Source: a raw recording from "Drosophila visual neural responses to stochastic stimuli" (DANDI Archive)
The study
The authors image neurons of the motion-detection circuit in the optic lobe of living fruit flies by two-photon microscopy during visual stimulation. They alter ion channel expression in single cell types, including the amacrine cell CT1, to ask how input timing sets the speed tuning of the direction-selective cells T4 (light edges) and T5 (dark edges).

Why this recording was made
It is one of many, collected to compare T4/T5 responses between manipulated and control flies. By its label this female is a genetic control: CT1 driver, no manipulation. T4 and T5 express GCaMP6f (brighter when calcium rises). Left panel: fluorescence, fixed contrast. Right panel: dF/F against each pixel's 25th percentile in the clip, black -30.9%, white +448.8%. 195 frames, 0 to 59.69 s, each averaging 4 raw frames (about 0.31 s; assumes 13 Hz, though a series header says 3 Hz). This is the first 780 of 12762 raw frames. Stored frames appear already motion-corrected, so black margins and jumps can occur; bleaching is uncorrected. Stripes or uniform flicker are probably stray stimulus light. The session included random gratings, but stimulus content and times in this clip are not stored. No scale; orientation unknown. Not chosen for its content; it may be uneventful.

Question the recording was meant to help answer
When, where and how strongly does calcium change in T4 and T5 cells of a control fly during a visual stimulus session?

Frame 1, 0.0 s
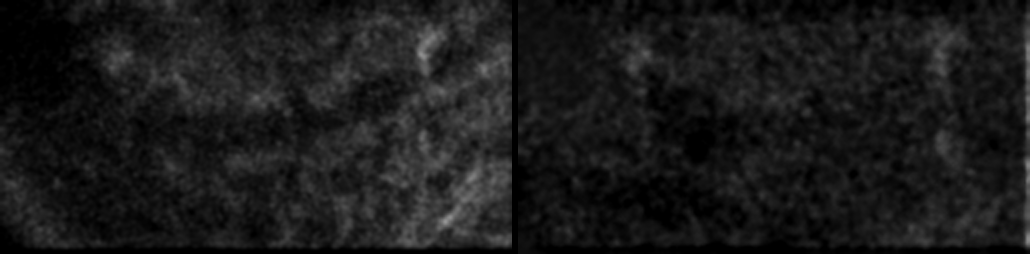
T4 and T5 cells are the first strongly direction-selective neurons in the fly's motion pathway. In earlier work, T4 dendrites in medulla layer 10 and T5 dendrites in lobula layer 1 were shown to combine inputs from neighbouring points in space that differ in timing and sign. Their axons then sort into four lobula plate layers, one per preferred direction. CT1, a wide-field GABAergic amacrine cell whose terminals work column by column, contacts both dendritic layers and is thought to inhibit them (PMC7069908, PMC8371135). The study alters ion channels in cells such as CT1 to ask whether input timing sets speed tuning; this control fly shows the circuit unmanipulated.

GCaMP6f reports calcium in T4/T5 neurites, probably dense neuropil here, though the frame does not identify layers or separate T4 from T5. Most of the population is near its resting calcium level: dF/F is low and grainy across the tissue. A few small patches of neurite are modestly raised, including one that coincides with the brightest cluster in the raw fluorescence, so a few groups of cells may be weakly active or still recovering from earlier input. A single frame cannot separate that from noise or slight tissue movement, and the bright strip along the border is probably a motion-correction artefact.

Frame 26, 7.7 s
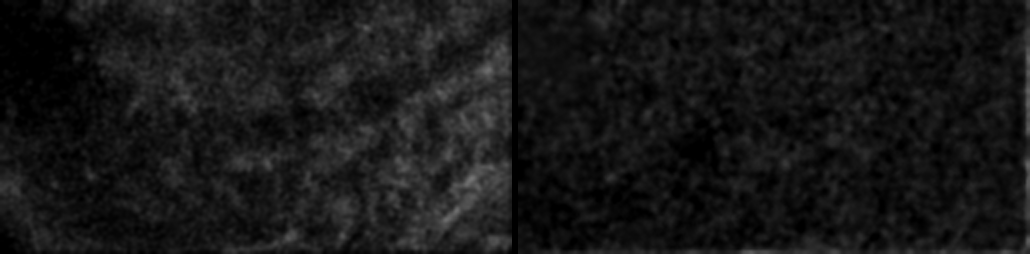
Several small groups of T4/T5 neurites carry calcium at the same time, then lose it at different rates as the population returns to rest. The brightest patch of 0.0 s was still rising: it reaches about 160% dF/F at 0.3 s, falls to less than half of that by 0.6 s and is low by 1.2 s, so it carried a real transient rather than noise. A mid-field cluster switches on in the same 0.3 s frame, stays near 100% until about 2.5 s and fades to rest only by 4.9 s. While it is active, a single thin, bent process lights up along its length, strongest at 0.9-1.2 s and nearly dark by 2.5 s, suggesting one cell or a few bundled neurites. Apart from a faint streak at 6.5 s, the tissue is then quiet to 7.7 s.

The patch's quick fall fits GCaMP6f after brief input, whereas the cluster probably received repeated or lingering input. Two of three other control flies are also active in the first second and then quiet, so this may be the tail of a stimulus that began before the clip. Tissue moving through the focal plane could contribute to the weaker changes.

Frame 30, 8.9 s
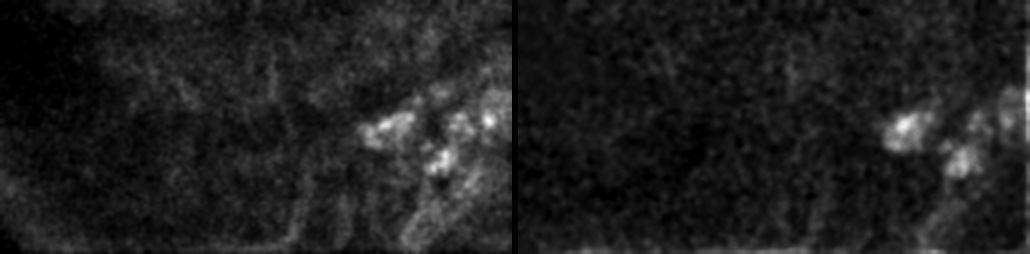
A confined group of T4/T5 neurites has switched from rest to strong calcium entry, the largest response so far, while most of the population stays quiet. A curved thin process brightens first, faintly at 8.0 s. A compact cluster in the neighbouring neuropil follows at 8.3 s, rises steeply by 8.6 s and is already weaker at 8.9 s. The cluster beside it begins almost together but is still climbing at 8.9 s, as are patches farther toward the tissue edge and another oblique process. By then the first process is dimming.

Raw fluorescence rises several-fold in the same structures without the surrounding tissue shifting, so excitation explains this better than focus drift. The staggered peaks probably mean that neighbouring columns or differently tuned cells are driven at slightly different times, as a moving edge would do, though unequal input strength could also produce them. Three other control flies leave rest within about two seconds of this moment in their own sessions, so a shared visual stimulus is a likelier driver than spontaneous activity. The blobs may be axon terminals or dendrites, with the thin processes linking arbors, but the layer cannot be identified.

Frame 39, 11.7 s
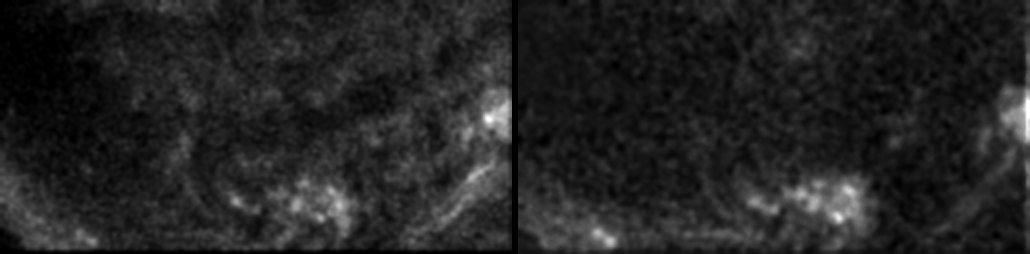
Calcium in the first strongly driven group of T4/T5 neurites peaks and clears while excitation moves to a different set. The cluster still climbing at 8.9 s is strongest at about 9.2-9.8 s, fades through 11.1 s and is near rest by 11.7 s. Its neighbour drops sooner, by 9.8 s, whereas the patch at the tissue edge stays active throughout. These differing durations suggest each group follows its own input. The main cluster stays bright for over a second, which points to sustained or repeated input rather than one brief GCaMP6f transient.

From 10.8 s, activity seems to step through previously quiet neuropil: a faint streak, then a bent chain at 11.1 s, then an adjoining broader cluster at 11.7 s as the chain dims. A separate patch along the opposite border also rises. The oblique process keeps its place, arguing against tissue shift. A local moving feature crossing the retinotopic map could produce this sequence, but unrelated neighbouring responses could too.

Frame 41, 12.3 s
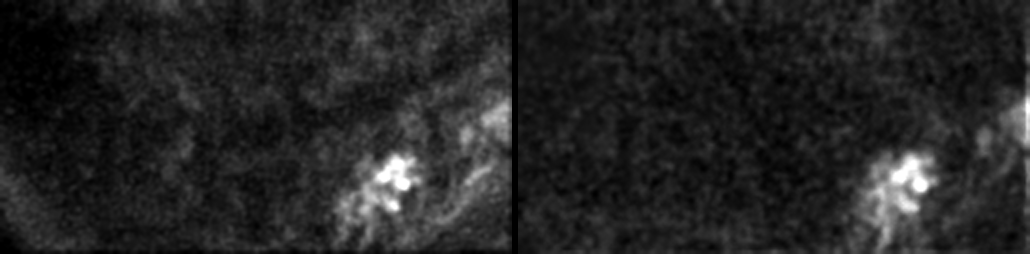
A wave of calcium entry now passes through neighbouring T4/T5 neurites, each group rising and clearing as the next takes over. The bent chain active at 11.7 s is almost at rest by 12.0 s, and the near half of the broad cluster has lost about half its signal. By then excitation centres on adjoining neuropil, and by 12.3 s it lies in a further set of bouton-like spots nearer the oblique process, with only a dimmer trail behind.

This steady, one-way progression toward the tissue edge strengthens the case for a moving edge or feature crossing the retinotopic map over unrelated neighbouring responses. Another control fly shows a wave with the same heading at the same moment of its session, which also argues against spontaneous spread. The oblique process stays put, so tissue drift is unlikely. The last spots respond about as strongly as the groups of 11.4 and 12.0 s, so tuning does not obviously differ along the path. Each group falls to roughly a third to a half within one frame, which is compatible with GCaMP6f kinetics at the labelled interval.

The opposite-border patch also returns to rest, whereas the tissue-edge patch remains active and a small neighbour joins it, probably under separate drive.

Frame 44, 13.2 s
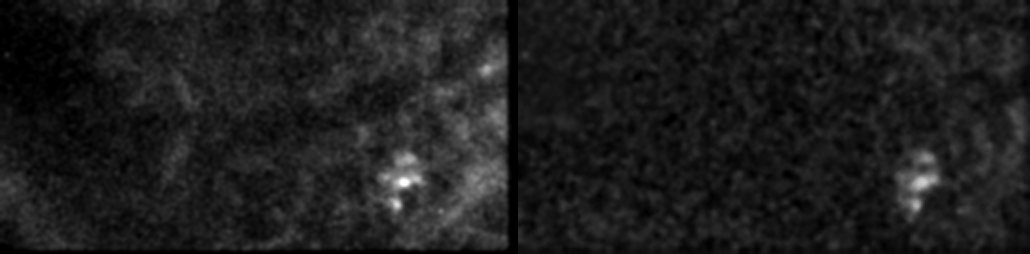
The wave of T4/T5 excitation stalls in its last set of bouton-like spots, and their calcium clears without a comparably strong next group taking over. The trailing neurites are almost at rest by 12.6 s, while the core spots dim more gradually and are still raised at 13.2 s. This uneven decay probably reflects longer drive or a larger calcium load in the core. A moving feature that stopped or left these cells' receptive fields would end the wave this way, but the next cells could simply lie outside the focal plane.

The tissue-edge patch, active since 8.9 s, also falls close to rest, so its separate drive has probably ended. The oblique process sharpens, then blurs by 13.2 s, and a nearby spot brightens in raw fluorescence with little dF/F change. Slight focus movement is therefore likely, which weakens my earlier use of that process as proof of stability. The core spots stay recognisable as they dim, so falling calcium remains the better explanation there.

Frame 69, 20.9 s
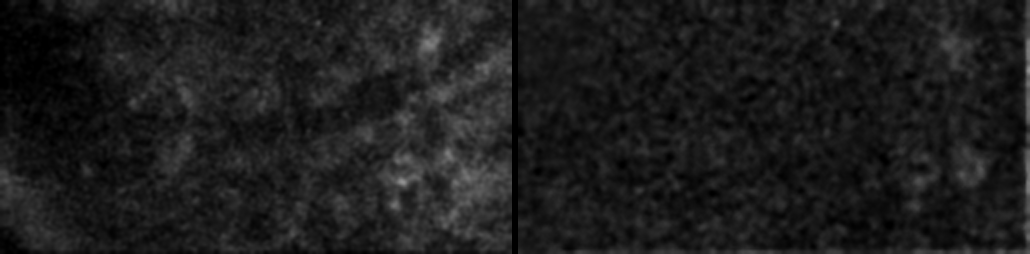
The T4/T5 population quietens after the wave, with the last-driven bouton-like spots slowest to recover, and then a few neighbouring neurites become weakly active again. Calcium in those spots falls to about 100% dF/F at 14.5 s and to 50-70% by 15.7 s, but then stays slightly above its level before the wave. At 17.8 s the spots flare briefly to about 100% again, alone, so they received or generated a small further input. A small neighbour toward the tissue edge is modestly raised at 14.5 s but gone by 15.7 s, so it did not carry the wave onward.

This long tail contrasts with the wave's earlier groups, which cleared within two or three frames. A larger calcium load or waning input could explain it, and a slightly different focal plane after the wave could add to the raised floor.

A diffuse patch in the neighbouring neuropil rises at 19.7 s and persists at 20.9 s. By then the old core spots are slightly raised again, and a separate patch nearer the opposite border brightens in both raw fluorescence and dF/F. These responses are far weaker than the wave, consistent with poorly matched motion or spontaneous input, though a small focus shift could contribute.

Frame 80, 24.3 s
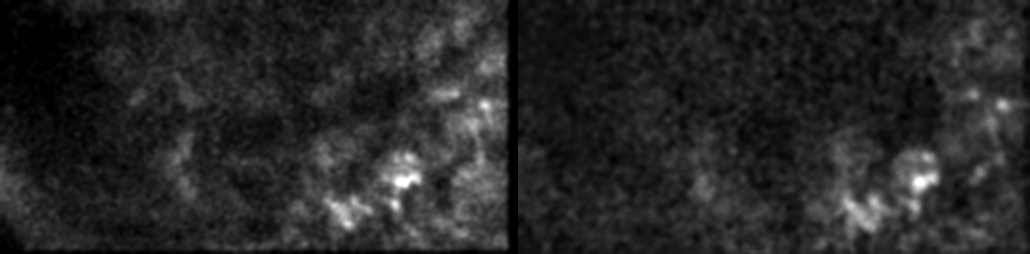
Two kinds of T4/T5 response now overlap: sustained calcium entry in the old core spots, and a fresh wave approaching them. The core and the neighbouring band of neurites rise together at 21.5 s and strengthen by 22.2 s. The band then fades by 23.7 s, while the core stays strongly raised through 24.3 s. More than two seconds at this level outlasts a single GCaMP6f transient, so the core probably receives continued or repeated input.

From 23.1 s, a diffuse patch of calcium appears in distant, quiet neuropil, shifts toward the core by 23.7 s, and reaches a branched cluster beside it at 24.3 s. This retraces the path of the 11.1-12.3 s wave through the same neurites, in the same direction and about 12.3 s later. Such repetition favours a recurring visual stimulus crossing the retinotopic map over a spontaneous wave, and another control fly repeats its own wave at the same time. A rounded halo of neurites around the core also brightens, as do new spots in the band, perhaps recruited by the same input.

The weak responses at 20.9 s now look like the onset of this activity rather than focus shift.

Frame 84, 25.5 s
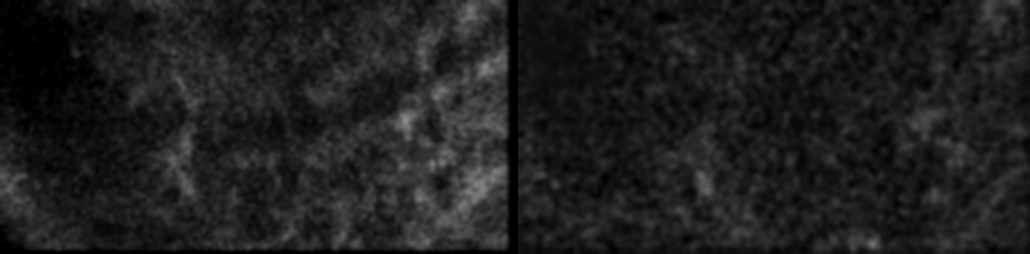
The second bout of T4/T5 excitation ends, and the population is near rest by 25.5 s. The branched cluster beside the core loses its signal by 24.6 s, while weaker spots appear under the core; by 24.9 s activity lies slightly farther on, and a single spot lingers faintly through 25.2 s. This may be the wave's weak tail. The core breaks into a different pattern of spots at 24.6 s and is nearly dark by 24.9 s, whereas a bouton-like spot in the neighbouring band brightens at 24.6 s and holds until 24.9 s, suggesting separate drive.

Input probably stopped or moved on, but falling calcium may not explain everything. The neuropil texture around the core also changes, with oblique fibres emerging near the tissue edge, while the distant branched process stays recognisable. This suggests local tilt or a focus shift, which could hasten the apparent loss and rearrange the core. The halo I attributed to recruited neurites at 24.3 s is therefore less certain.

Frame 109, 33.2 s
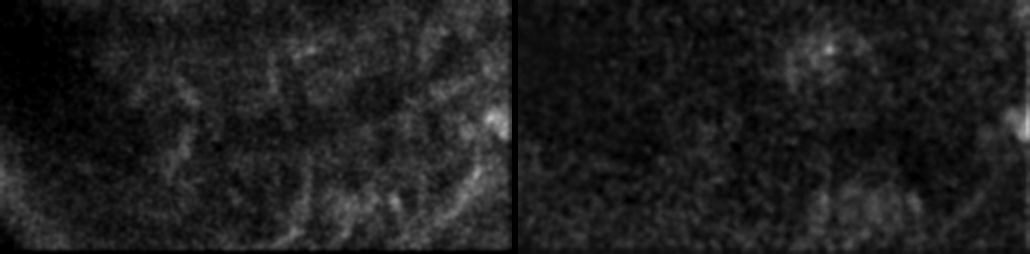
A short, sharply confined burst of T4/T5 activity gives way to several seconds of rest, and then separate groups of neurites become active one after another. At 26.8 s a thin, curved process carries raised calcium along its length, probably in one neurite or a small bundle, while a compact group at the field edge is strongly active. This is apparently the process that lit up at 1.2 s, so the same neurite is reused. Both signals are gone by 28.0 s, consistent with GCaMP6f following brief input. The population then stays near rest until a spotted patch along the path of the earlier waves rises faintly, clearly by 32.3 s.

By 33.2 s that patch has broadened, a second diffuse patch has appeared across the dark gap, and a stronger bouton-like group is active at the field edge, farther along it than the earlier one. Such spacing suggests a broader stimulus or several local inputs, with the patches switching on at least half a second apart. Thin fibres also appear in raw fluorescence with little dF/F change, so focus shift may contribute to the weak patches; the edge group's larger rise more likely reflects calcium entry.

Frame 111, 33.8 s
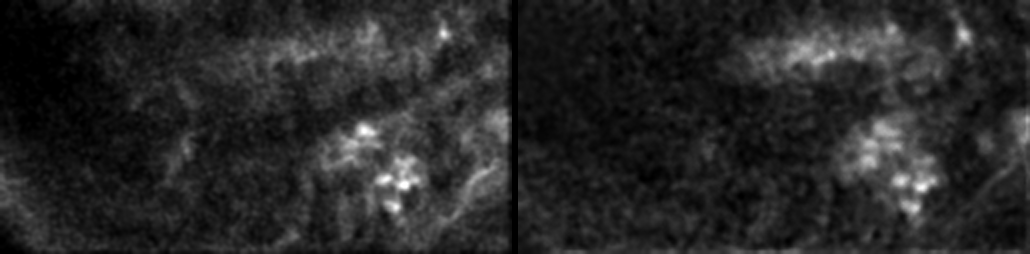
T4/T5 excitation now spreads from isolated groups to much of the population, the broadest response so far. The diffuse patch that was weak at 33.2 s rises sharply by 33.5 s, then extends along its neuropil in both directions into a continuous band by 33.8 s, so neighbouring neurites are recruited rather than the activity simply moving on. A separate bouton-like spot nearby also switches on at 33.5 s and stays active. Between the band and the tissue edge, a faint group at 33.5 s is followed at 33.8 s by two strongly active clusters of coarse spots, while the other weak patch and the edge group fade. The cluster nearer the tissue edge is the core arbor driven at 12.3 s and again at 21.5-24.6 s, recognisable by its spot pattern.

This near-simultaneous recruitment suggests a wide stimulus. It comes about 12 s after the last bout began, and three other control flies become active at the same time, so self-generated activity is unlikely. The smooth band and coarse spots may be different compartments, perhaps dendrites and axon terminals, but the layers are unconfirmed. The band's growth suggests its weak signal at 33.2 s was response onset, not focus shift; fibre sharpness still changes, so slight movement may contribute elsewhere.

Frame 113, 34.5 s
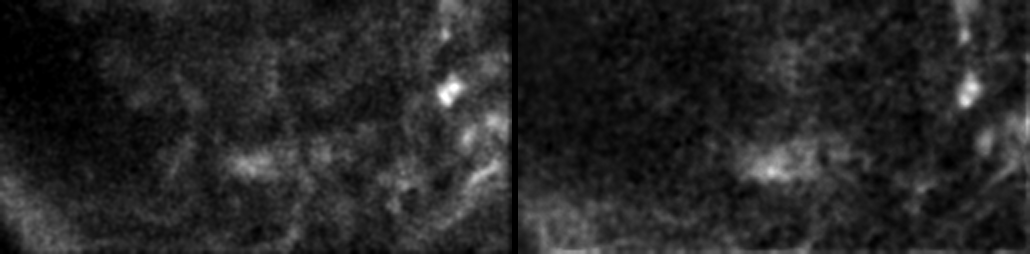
The broad recruitment of T4/T5 neurites breaks up within two frames, and a wave travels on through the neuropil in the opposite direction to the two before it. The band contracts to a weak central remnant by 34.2 s and is almost at rest by 34.5 s. The coarse core cluster nearest the tissue edge also fades, while calcium in its partner shifts into adjoining neuropil at 34.2 s, then into a more diffuse patch farther from that edge at 34.5 s. The waves of 11.1-12.3 s and 23.1-24.3 s ran toward the tissue edge along a neighbouring strip, whose neurites now stay nearly silent.

In T4 and T5, neurites in each lobula plate layer share one preferred direction (PMC5582866). Separate strips for opposite headings are what such layers would give if the stimulus reversed, although the strips are not identified here. Near the field edge, the bouton-like spot dims as a neighbour, faint at 34.2 s, becomes strongly active, and two edge groups stay raised.

These parallel handovers suggest that one moving edge or feature crosses several retinotopic compartments. The faint fibres hold their places, arguing against sideways tissue shift; the diffuse rise in the far corner could still be slight movement or stray light.

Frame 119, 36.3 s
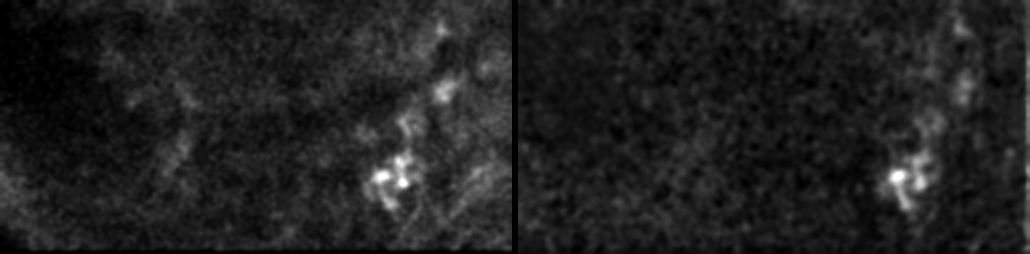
The T4/T5 wave runs out in the central neuropil, and after about a second of near rest there, the core arbor is strongly excited again. The diffuse patch strengthens at 34.8 s as its activity extends farther from the tissue edge. At 35.1 s only a weak trace remains, reaching a thin branched process, and this is almost gone by 35.4 s. Continued travel in the same direction supports a moving edge or feature, with falling drive or poorer tuning probably ending the wave.

Meanwhile, the core spots, which took part in the 33.8 s response and the earlier bouts, stay weakly raised from 35.1 s to 36.0 s, then rise steeply at 36.3 s, with fainter spots linking them to the slowly dimming edge bouton. The wave had already moved away from them, so this second rise needs a further input, perhaps a later part of the stimulus or an edge of the other contrast. Such a jump could also reflect voltage-gated calcium entry, since earlier work found that voltage-to-calcium conversion in T4 is nonlinear. The branched process keeps its place, so sideways shift is unlikely. The far-corner rise also fades, but its origin remains unclear.

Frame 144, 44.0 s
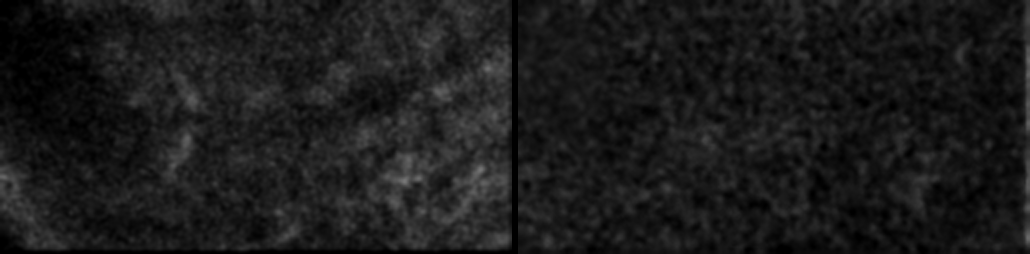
The core arbor of T4/T5 neurites now holds calcium high in place for more than five seconds, instead of passing excitation on. After its jump at 36.3 s it keeps its lobed shape at about 200-320% dF/F through 41.5 s and falls close to rest by 42.5 s. A weaker second rise, near 110%, follows at 42.8-43.7 s before rest at 44.0 s. Neurites linking it to the edge bouton are strongest at 36.6 s and almost at rest by 38.8 s, while that bouton fades slowly.

This plateau outlasts a single GCaMP6f transient, so local input was probably sustained or repeated. Tm9, a cholinergic input to T5, responds persistently in earlier work (PMC7069908, PMC8371135), so a nearly stationary dark feature could contribute; slow calcium removal or intrinsic activity is also possible. The second rise favours renewed input over slow removal alone. A grating would probably excite neighbours too, yet they stay quiet. The lobes fall together, suggesting one arbor or a few sharing input. The cluster's shape persists and the distant branched process stays recognisable, so falling calcium explains the loss better than focus shift.

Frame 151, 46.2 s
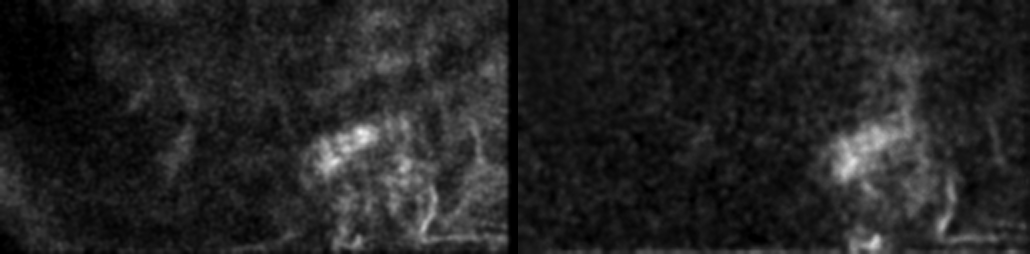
T4/T5 excitation starts in the core arbor and then spreads into a much larger set of neurites. The population stays at rest until 44.6 s. At 44.9 s the four or five bouton-like spots that held calcium at 36.3-41.5 s switch on together again, and they strengthen by 45.5 s while their neighbours stay quiet. The same arbor has taken part in each bout since 12.3 s, probably the terminal of one cell or of a few sharing input. By 45.8 s the spots are dimming while calcium rises along a strand of neurites leading away from them, and in a separate patch farther along. At 46.2 s the spots are weak; a smooth band beside the strand is strongly active, along with a field-edge cluster and a thin curved process, probably an axon or neurite bundle.

Handover from spots to band, away from the tissue edge as at 34.2-34.8 s, fits an edge or feature moving across the retinotopic map. The bout starts about 12 s after the previous one, as expected of a regular stimulus. The simultaneous recruitment of other compartments suggests wide or strong drive. Several fibres also sharpen together, so a slight focus shift may contribute, although the distant branched process keeps its place.

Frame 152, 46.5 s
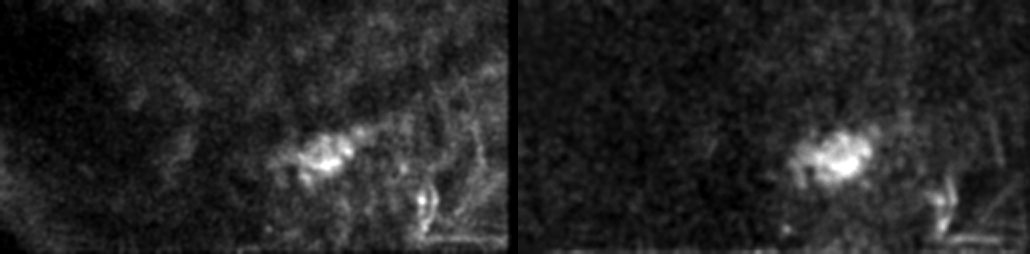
T4/T5 excitation moves along the band and concentrates at its leading end. The strand and the half of the band next to it fall almost to rest within one frame, while calcium in the far half climbs to the top of the dF/F scale, near 450%, and spreads into neurites beyond it that were quiet at 46.2 s. Handover from spots to strand to band to this cluster keeps one direction, which favours a local feature crossing the retinotopic map over the wider drive I considered at 46.2 s. The peak could mean that these cells are better tuned to the motion, or that their responses overlap briefly.

The field-edge cluster also drops close to rest, but the thin curved process stays active and bouton-like spots beside it brighten, probably under separate input or as a branch of the same arbor. Oblique fibres near the tissue edge change slightly, so small focus movement may add to the weaker changes there, though hardly to the main cluster's large rise.

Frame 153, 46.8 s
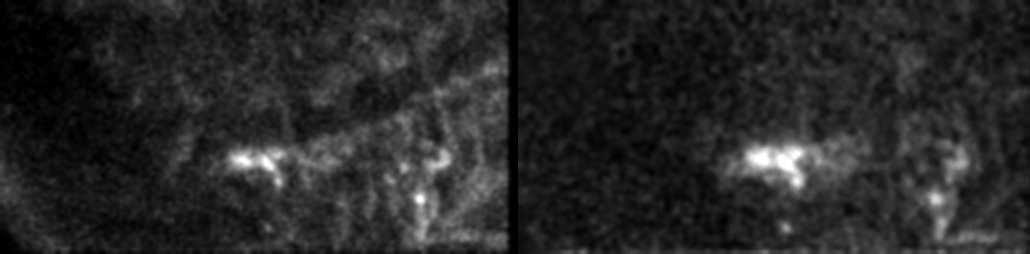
The T4/T5 wave moves on at full strength: the cluster that peaked at 46.5 s falls to about 40% of its peak, and the neurites ahead of it take over. A short side branch and diffuse patch there, only modestly raised at 46.5 s, now reach the top of the dF/F scale as a compact, branched group. The branch brightens where it already lay, and a small spot nearby keeps its place, so new cells are recruited rather than the same ones shifting.

This one-way handover retraces the strip used at 34.2-34.8 s, through the same neurites, in the same direction and about 12.3 s later. A recurring stimulus crossing the retinotopic map explains that better than a spontaneous wave would. Strong calcium in successive groups weakens my suggestion that the 46.5 s cells were specially tuned. The decay within one frame is compatible with GCaMP6f at the labelled interval.

Near the field edge, the curved process fades while a bouton-like spot persists and a lobed group farther along it brightens. The neuropil boundary also sharpens, so focus change may contribute to these weaker changes.

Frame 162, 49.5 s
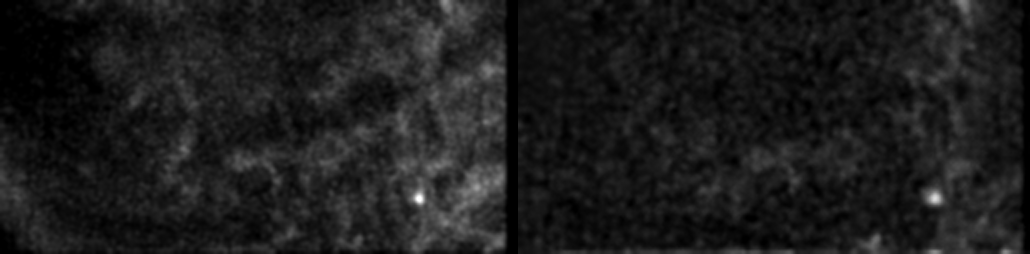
The strong T4/T5 wave ends, and weaker excitation settles in neurites behind it, toward the field edge, until one bouton-like spot carries most of the remaining signal. The branched group is almost at rest by 47.4 s, with only a faint patch well ahead of it that is gone by 47.7 s, so the wave probably lost its drive or left the focal plane. Two rounded clusters near the field edge are strongest around 47.7 s. The outer one fades by 48.6 s, while the inner one persists, joined by a chain of spots ending at the bouton, and is weak by 49.2 s.

The bouton is active at 46.8 s, dimmer at 48.0 s and bright again from 48.6 s to 49.5 s. This suggests renewed, local input to one terminal, although movement through focus could contribute: nearby fibres sharpen at 47.4 s and the surrounding texture changes from 49.2 s. That movement makes the weaker clusters' rise and loss less certain than the wave's.

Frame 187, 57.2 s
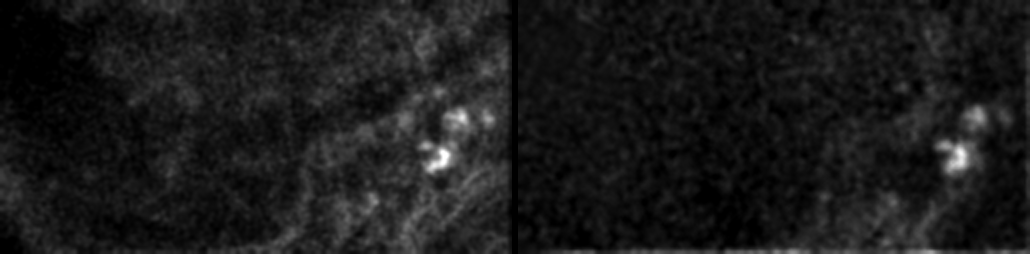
The T4/T5 population rests for about six seconds, then a compact set of neurites near the field edge is strongly excited. The lone bouton of 49.5 s has lost its signal by 50.8 s, so its renewed input was brief. Apart from faint patches around 51 s and 55 s, the neuropil stays near baseline through 56.0 s; a weak spotted patch then precedes the response at 56.3-56.6 s. By 57.2 s a curved, lobed group carries high calcium, with a weaker rounded cluster and a small spot beside it. The sharp lobes suggest axon terminals of one cell or a few sharing input.

These are the neurites that opened the bout at 8.3-8.6 s, switching on in the same place 48.6 s later. They were not the first to fire in the bouts between, so the stimulus has probably returned to one shown before rather than simply repeating every 12 s.

The distant branched process blurs while oblique fibres and a neuropil border sharpen near the tissue edge. The same fibres brightened at this stage of the 8.3-8.9 s response, so their modest dF/F rise may be calcium in axons carrying it, although movement tied to the stimulus is not excluded.

